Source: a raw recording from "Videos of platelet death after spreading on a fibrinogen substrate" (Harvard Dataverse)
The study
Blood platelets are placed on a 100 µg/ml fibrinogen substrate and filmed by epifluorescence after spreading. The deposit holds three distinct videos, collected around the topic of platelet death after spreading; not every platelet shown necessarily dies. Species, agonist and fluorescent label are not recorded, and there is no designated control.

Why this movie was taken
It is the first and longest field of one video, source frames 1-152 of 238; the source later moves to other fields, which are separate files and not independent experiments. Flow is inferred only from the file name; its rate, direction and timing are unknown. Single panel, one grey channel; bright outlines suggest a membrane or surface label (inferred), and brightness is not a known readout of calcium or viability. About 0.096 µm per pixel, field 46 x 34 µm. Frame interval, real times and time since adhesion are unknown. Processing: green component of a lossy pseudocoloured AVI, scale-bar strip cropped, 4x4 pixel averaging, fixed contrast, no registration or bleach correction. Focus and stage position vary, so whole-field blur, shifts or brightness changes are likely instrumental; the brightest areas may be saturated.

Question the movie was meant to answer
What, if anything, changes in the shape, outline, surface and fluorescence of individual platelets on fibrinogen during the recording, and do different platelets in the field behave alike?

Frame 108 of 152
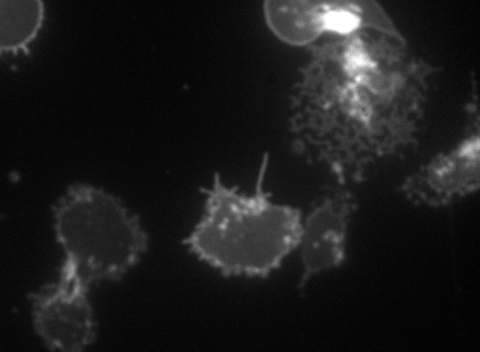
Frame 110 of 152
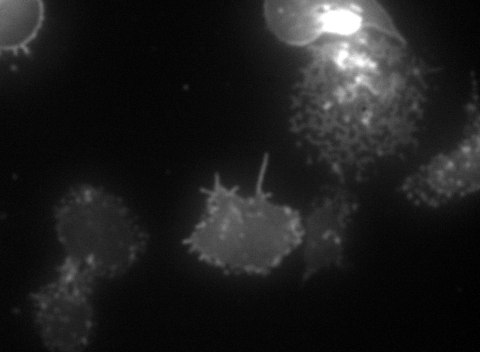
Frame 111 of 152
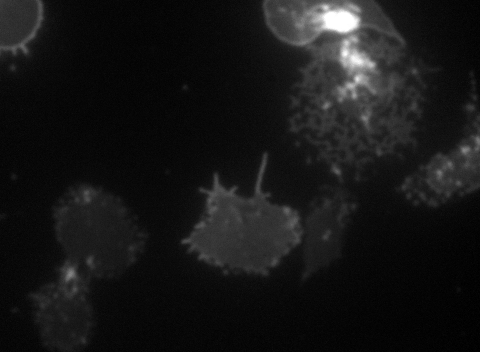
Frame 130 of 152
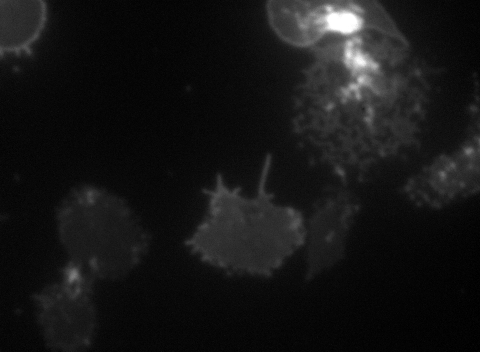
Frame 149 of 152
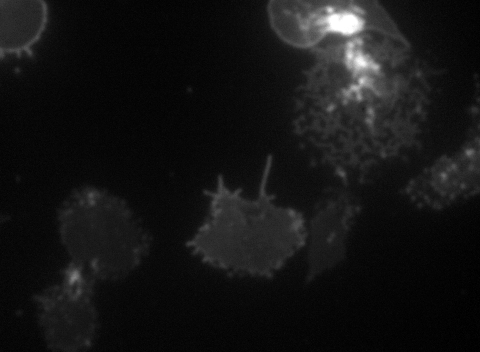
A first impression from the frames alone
Raised membrane label is lost almost together from several platelets while substrate-bound sheets and the filopodium remain. Seen: over frames 109-111 a haze rises and clears; the central platelet's concave-margin folds and inner spots, the small platelet's rim and captured spot, and much of the paired platelets' rims and bridge label disappear and do not return. The long filopodium and spikes stay sharp, which argues against focus or lamp change alone. Inference: this could be unroofing, with the upper membrane torn away and the lower sheet left behind, or sudden flattening of folds with label release. Shear or a bath change is a candidate trigger, known only from the file name in the case of flow. If the upper membrane was lost, the flat, spiky outline that remains would be a misleading sign of an intact platelet.

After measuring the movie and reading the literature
Neighbouring platelets abruptly lose fluorescence in sequence
In one field, a glow spread out of focus around seven platelets or platelet groups within three frames, starting with one at the edge, and four of the seven then lost a third to nearly half of their fluorescence for good while their flat outlines stayed; why is untested.

Whether these platelets lost their upper membrane cannot be decided: there is no leakage dye, z-stack or flow record, and the one available test went against it. Removing one of two equally bright layers should halve the smooth sheet, yet in 4 of 4 strongly affected platelets it kept 69-82%.

What is seen is a real and ordered event in one field. In frame 108, 1 of 7 measured objects changes: the platelet at the right edge, with a streak about 10 um long running down from it for that frame only. In 109 all 7 have changed and halos spread around them; by 111 the field is sharp and dim. Four of 7 (small, central and the two paired platelets) keep 54-66% of their fluorescence. Three keep more: right edge 79%, top complex 86%, top-left disc 92%. In the four, rims, folds and spots lose most. Outlines, spikes and filopodium stay in place, and nothing recovers by frame 152.

The microscope is an unlikely cause. Glass specks keep contrast and width through the event, whereas a true focus loss at frame 85 abolishes them. Their brightness falls only about 10%. Averaging, compression and fixed contrast blur detail and make ratios approximate, but do not readily produce unequal permanent losses with steady specks. Frames 109-110 are brighter overall than both neighbours, so they are not blends.

A push from the liquid is the likeliest trigger, about 60%, inferred from the one-frame lead, the streak and the spread across separate cells; flow is known only from the file name. Torn upper membrane is about 35% and collapse or bursting of raised folds about 30%. Several measurements resist a simple tear. The filopodium, offered as the unaffected reference, loses 46%. Total light rises about 10% in 109 and the disc and top complex brighten by 22-25% in 110, which suits a liquid film or interface better. Haze is not displaced along the streak, and no sheet is seen leaving.

The event repeats in 0 of 5 other movies. Two later fields of the same video show a related, more destructive disturbance with halos and a sheet sweeping in, which are not independent. One flow movie brightens instead, and one of the two other movies was only sampled.

The deposit has no paper and its record does not mention this. The nearest paper opened, PMC4895337, removes the tops of adherent cells with bubbles as a preparation; PMC5459805 shows synchronised ballooning in platelet aggregates. What may be new is only the live sequence in spread platelets, and my search was narrow.

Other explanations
1. Folds collapse, or membrane balloons and bursts, without unroofing: about 30%. For: haze then loss; partial core loss. Against: no individual vesicle resolved. Platelet-driven synchronous ballooning is less likely because separated objects change within two frames.
2. Air-liquid interface or thinning liquid film as the main optical cause: about 15%. For: halos and the transient extra light (whole field +10% at 109; disc and top +25% and +22% at 110); later fields show persistent halos and a sheet sweeping in. Against: it does not alone explain a permanent patterned loss once the image is sharp. It could be the trigger for either membrane account.
3. Bath exchange or stripping of label: about 12%. For: filopodium loss and slow later fade. Against: disc loses 8%, specks about 10%, rims far more than cores.
4. Focus, lamp, exposure or splice: about 3%. Against: speck focus and flux, unequal losses, one-frame lead.
5. Other: about 5%.

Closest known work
Nearest opened: PMC4895337 (passages): sonication bubbles rupture the upper membrane of adherent cells to expose the inside. Same: the outcome proposed by one explanation, and a liquid or bubble force. Differs: deliberate, not platelets in the passages read, not filmed live.
Also opened: PMC5459805 (passages): platelets in aggregates balloon in synchrony and then release microvesicles, on collagen and on fibrinogen when thrombin can form. Same: near-synchronous membrane change in platelets. Differs: thrombin- and calcium-dependent and within aggregates; here an edge object leads and flat footprints remain.
PMC4458878 (opened): the searched words gave nothing on unroofing.
Not opened, abstract only: PMC6012506 (ballooning, procoagulant spreading); PMC5514131 (spread platelets on fibrinogen lose area under high shear after prostacyclin).
Left as new: only the live sequence of haze and patterned loss in one field; the searches covered titles and abstracts of open papers, so absence is weak evidence.

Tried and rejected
Rejected as causes: focus step (speck contrast and width kept; frame 85 as positive control); lamp or exposure step (specks 0.90, disc 0.92); one blur-and-gain model (R2 0.84, against 0.96 at the focus loss and 0.99 for 84->87); a blend of frames (109 and 110 have higher field means than both 108 and 111).
Failed predictions of unroofing: fall to half in smooth cores (0 of 4); haze displaced along the streak (not seen); filopodium as unchanged reference (-46%).
Failed replicates: frame 14, where only the top platelet turns into a network without general loss; scippingflow_bad, which brightens.
Processing: 4x4 averaging, lossy AVI and fixed contrast cannot easily create a permanent object-by-object loss with steady specks, but they hide fine detail, and contrast offset makes ratios approximate. Saturated pixels (447 in 108, 678 in 110, 359 in 111) make bright-object values less reliable. The excerpt ends 41 frames after the step, so later recovery is unknown.

